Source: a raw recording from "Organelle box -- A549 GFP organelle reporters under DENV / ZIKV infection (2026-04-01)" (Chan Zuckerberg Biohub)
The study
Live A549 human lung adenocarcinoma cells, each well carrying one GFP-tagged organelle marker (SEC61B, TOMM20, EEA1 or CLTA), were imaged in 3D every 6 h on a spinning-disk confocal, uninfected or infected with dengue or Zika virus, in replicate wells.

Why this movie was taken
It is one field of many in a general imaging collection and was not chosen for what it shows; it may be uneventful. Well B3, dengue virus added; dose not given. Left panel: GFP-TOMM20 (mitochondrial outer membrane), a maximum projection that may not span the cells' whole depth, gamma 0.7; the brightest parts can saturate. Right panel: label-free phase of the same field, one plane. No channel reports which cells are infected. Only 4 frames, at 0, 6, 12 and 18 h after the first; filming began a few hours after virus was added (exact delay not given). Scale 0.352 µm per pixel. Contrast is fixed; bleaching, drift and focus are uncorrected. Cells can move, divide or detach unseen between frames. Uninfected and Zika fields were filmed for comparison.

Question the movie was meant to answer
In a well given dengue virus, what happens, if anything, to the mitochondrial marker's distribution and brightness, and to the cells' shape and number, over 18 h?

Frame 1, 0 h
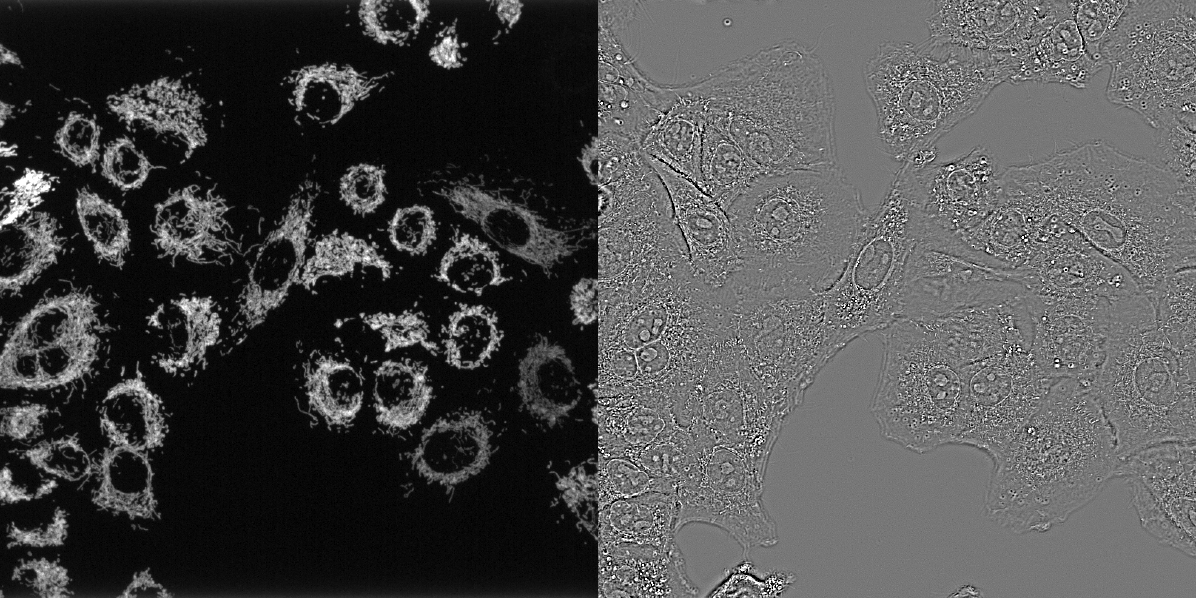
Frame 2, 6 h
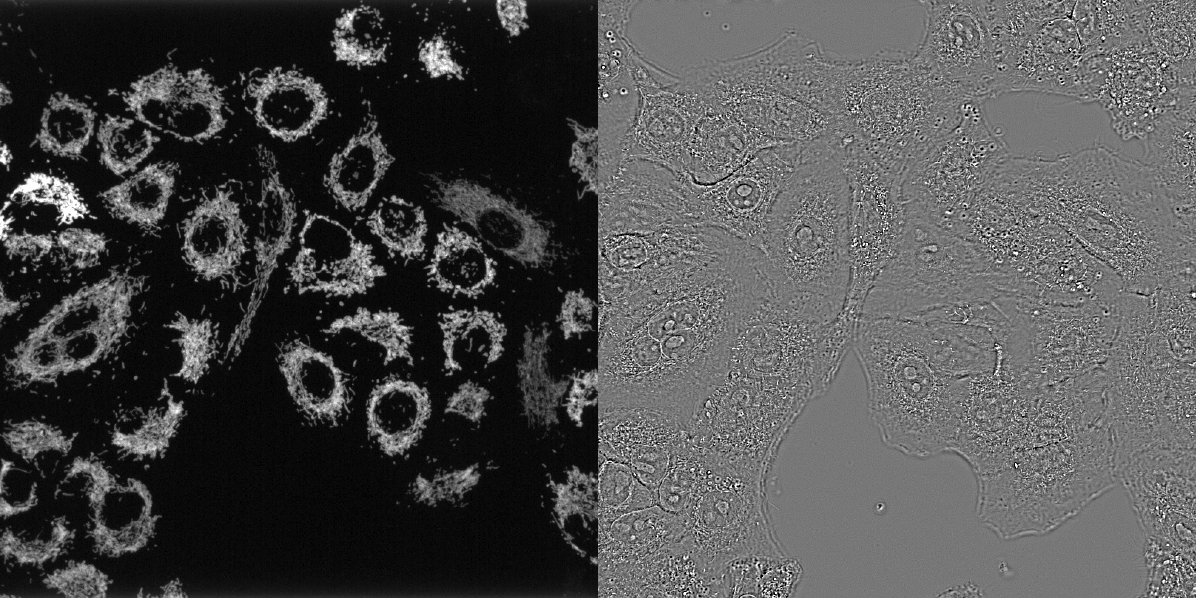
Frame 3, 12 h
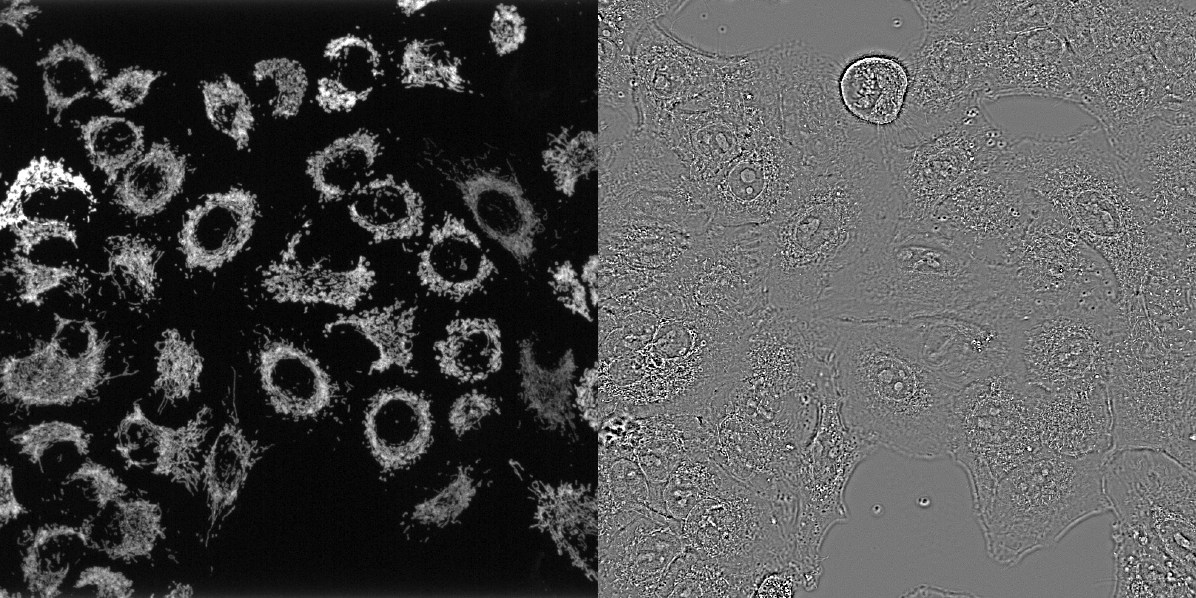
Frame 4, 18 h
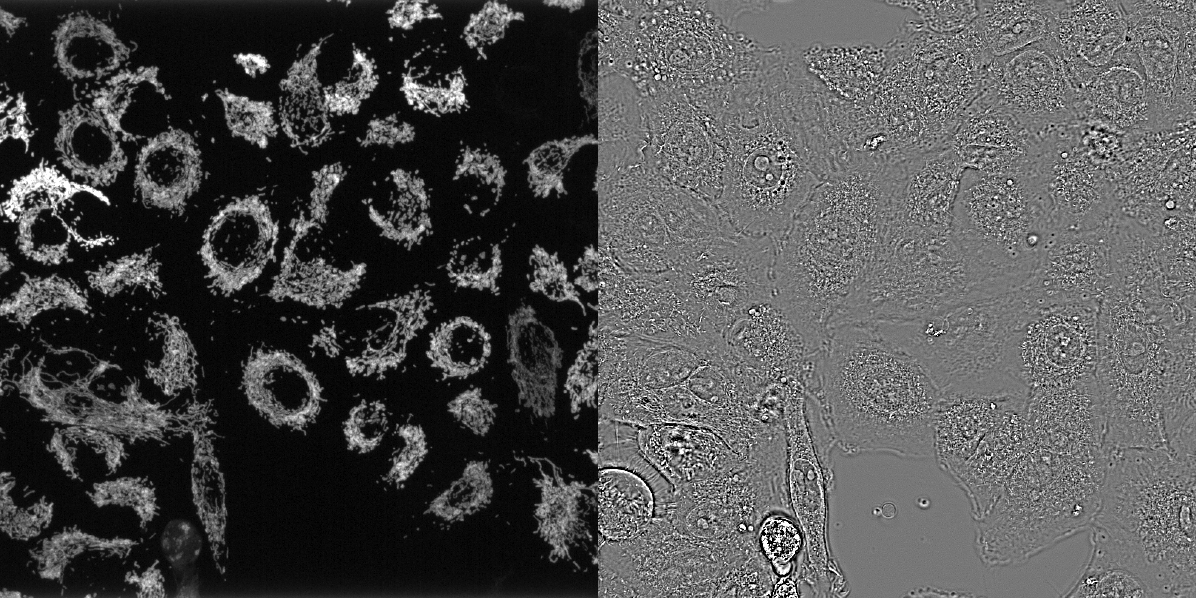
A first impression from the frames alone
Mitochondria of the trinucleate cell pass from an internuclear mesh, to a one-sided mass, to a band of long parallel tubules. Seen: mitochondria thread between the nuclei at 0 and 6 h, lie densely on one side with one nucleus bare at 12 h, and form long, nearly parallel tubules with thin strands arching around empty nuclear spaces at 18 h. This is the largest network change in the field. Known: mitochondria follow microtubules, and reduced DRP1 fission elongates them; dengue has been reported to do the latter. Inference: stretching with microtubule realignment is simplest. Reduced fission, or a neighbour's network overlapping in projection, are alternatives. Dense packing at 12 h hides tubule length, so true elongation is unproven.

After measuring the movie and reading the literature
Mitochondria rearrange as a three-nucleus cell changes shape
In one cell with three nuclei, the mitochondria went from a mesh around the nuclei, to a dense clump, to a band of parallel threads while the cell moved and changed shape; the cause was not tested, and nothing ties it to dengue virus.

What cannot be tested comes first. There is no tubulin label, z-stack, infection marker or fast imaging, so the cause of this change is inferred. The event was seen in one cell over four frames.

That cell carries three touching nuclei, visible in phase inside a mitochondrial mesh at 0 and 6 h. At 12 h the mitochondria are packed to one side, with one nucleus ringed by a thin strand. At 18 h they form a band of roughly parallel tubules below two large holes crossed by fine strands. Two nuclei fill these holes and a third fits a gap in the band, so it is probably the same cell. The first reader's description holds.

A maximum projection can add a neighbour's mitochondria and can hide tubule length in dense areas. Total signal falls, 1986 to 1490, while a neighbour alone held 949. With the unassigned right-hand tangle the 18 h total is 1673. A whole superimposed neighbour is therefore unlikely, but part of one is possible because that neighbour was not securely traced.

The most likely reading is reshaping of a moving cell with mitochondria following the cytoskeleton. Order is higher in the two elongated frames (0.22 at 6 h, 0.18 at 18 h) than in the two rounder ones (0.12, 0.10). The most elongated frame is not the most ordered, and the best half of the cell is as ordered at 6 h (0.29) as at 18 h (0.28). Across 407 cell-frames, shape predicts direction better than it predicts order strength (rho 0.19), and does not predict segment length (rho 0.01). Mitochondrial alignment with microtubules is established in other cells.

Did tubules lengthen? Segments over 5 µm rise from 8% to 20% of skeleton length, but on 4 and 11 segments, with overlapping intervals, and the rise nearly vanishes at a stricter threshold. Lengthening is unproven.

A viral cause has little support. High long-segment values occur in 22 of 300 cell-frames in dengue wells and 1 of 54 uninfected. This leans toward dengue but is not significant (p=0.23), medians are alike, and the fields do not lengthen over time. Published dengue effects include fragmentation in A549 and elongation (review).

A similar band appears in one of five other movies, from the same well, and ordered cells occur in uninfected cells too, 4 of 54. The one other multinucleate cell examined closely kept its mesh. The sequence is real as a picture, but it is a single case of a known kind of rearrangement. The dataset has no paper.

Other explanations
(1) Net tubule elongation caused by dengue: about 4%. For: long fraction 0.083 to 0.203 in this one cell; cells at or above 0.203 are 22 of 300 cell-frames in dengue wells and 4 of 53 in Zika against 1 of 54 uninfected (counts). Against: the dengue-uninfected difference is not significant (Fisher p=0.23, a check, and cell-frames are not independent); field values do not rise over time (0.115, 0.083, 0.081, 0.081) and p90 is about 3.6 µm in all conditions; infection unknown; published effects go both ways.
(2) Net elongation not due to virus: about 12%, may coexist with reshaping. For: same numbers; a DENV1_7 cell goes 0.102 to 0.183. Against: threshold-sensitive, intervals overlap, and unpacking the dense mass would expose longer segments.
(3) A neighbour's mitochondria forming a material part of the band's right end: about 15%. For: the 12 h neighbour was not securely traced to 18 h; tangle unassigned; some added signal would be hidden by the falling total. Against: total stays far below cell plus neighbour; no fourth nucleus clear in phase.
(4) Drift, focus, bleaching or display: under 3%. Neighbours are sharp, saturation at most 0.24% of pixels, field total rises.

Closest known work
PMC10008531 (opened), the nearest: mitochondria co-align with microtubules in Xenopus melanocytes and lose this after nocodazole; same principle, different cells, no multinucleate cell, no change over hours. Left as new: only this one trinucleate A549 example, without microtubules imaged. PMC4696832 (opened): dengue in A549 impairs fusion; short/fragmented mitochondria with the active viral protease; opposite morphology. PMC12469820 (opened review): reports both fragmentation and DRP1-linked elongation in dengue, citing Barbier 2017, not opened. PMC6199859 (opened): polynucleate A549 cells after staurosporine; passages read do not treat mitochondrial layout. PMC5093320 (abstract only): microtubule alignment follows epithelial cell shape in Drosophila. PMC4812650 (opened): microtubule-dependent mitochondrial positioning in cytokinesis.

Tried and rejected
Small-window coherence (18 h maximum 0.47 against 0.52-0.60 earlier) and windowed order (0.24 against 0.31-0.33) did not mark out the 18 h band. My earlier comparison with DENV1_7 mixed whole-outline and windowed order; redone with one measure in a check. The band order of 0.38 used another weighting and is replaced by 0.28. Automatic order counts found 0 of 70 DENV1_7 cell-frames at 0.30 or more although a hand outline there gives 0.37, so touching cells are missed; the only segmented cell-frame at 0.30 or more in any movie is uninfected. Whole-field segmentation merged the cell with neighbours at 18 h, hence hand outlines. Median long-segment fraction is 0.073-0.087 in all six movies; the upper tail is lower in the uninfected field (95th percentile 0.184 against 0.213-0.252), not significant on counts.

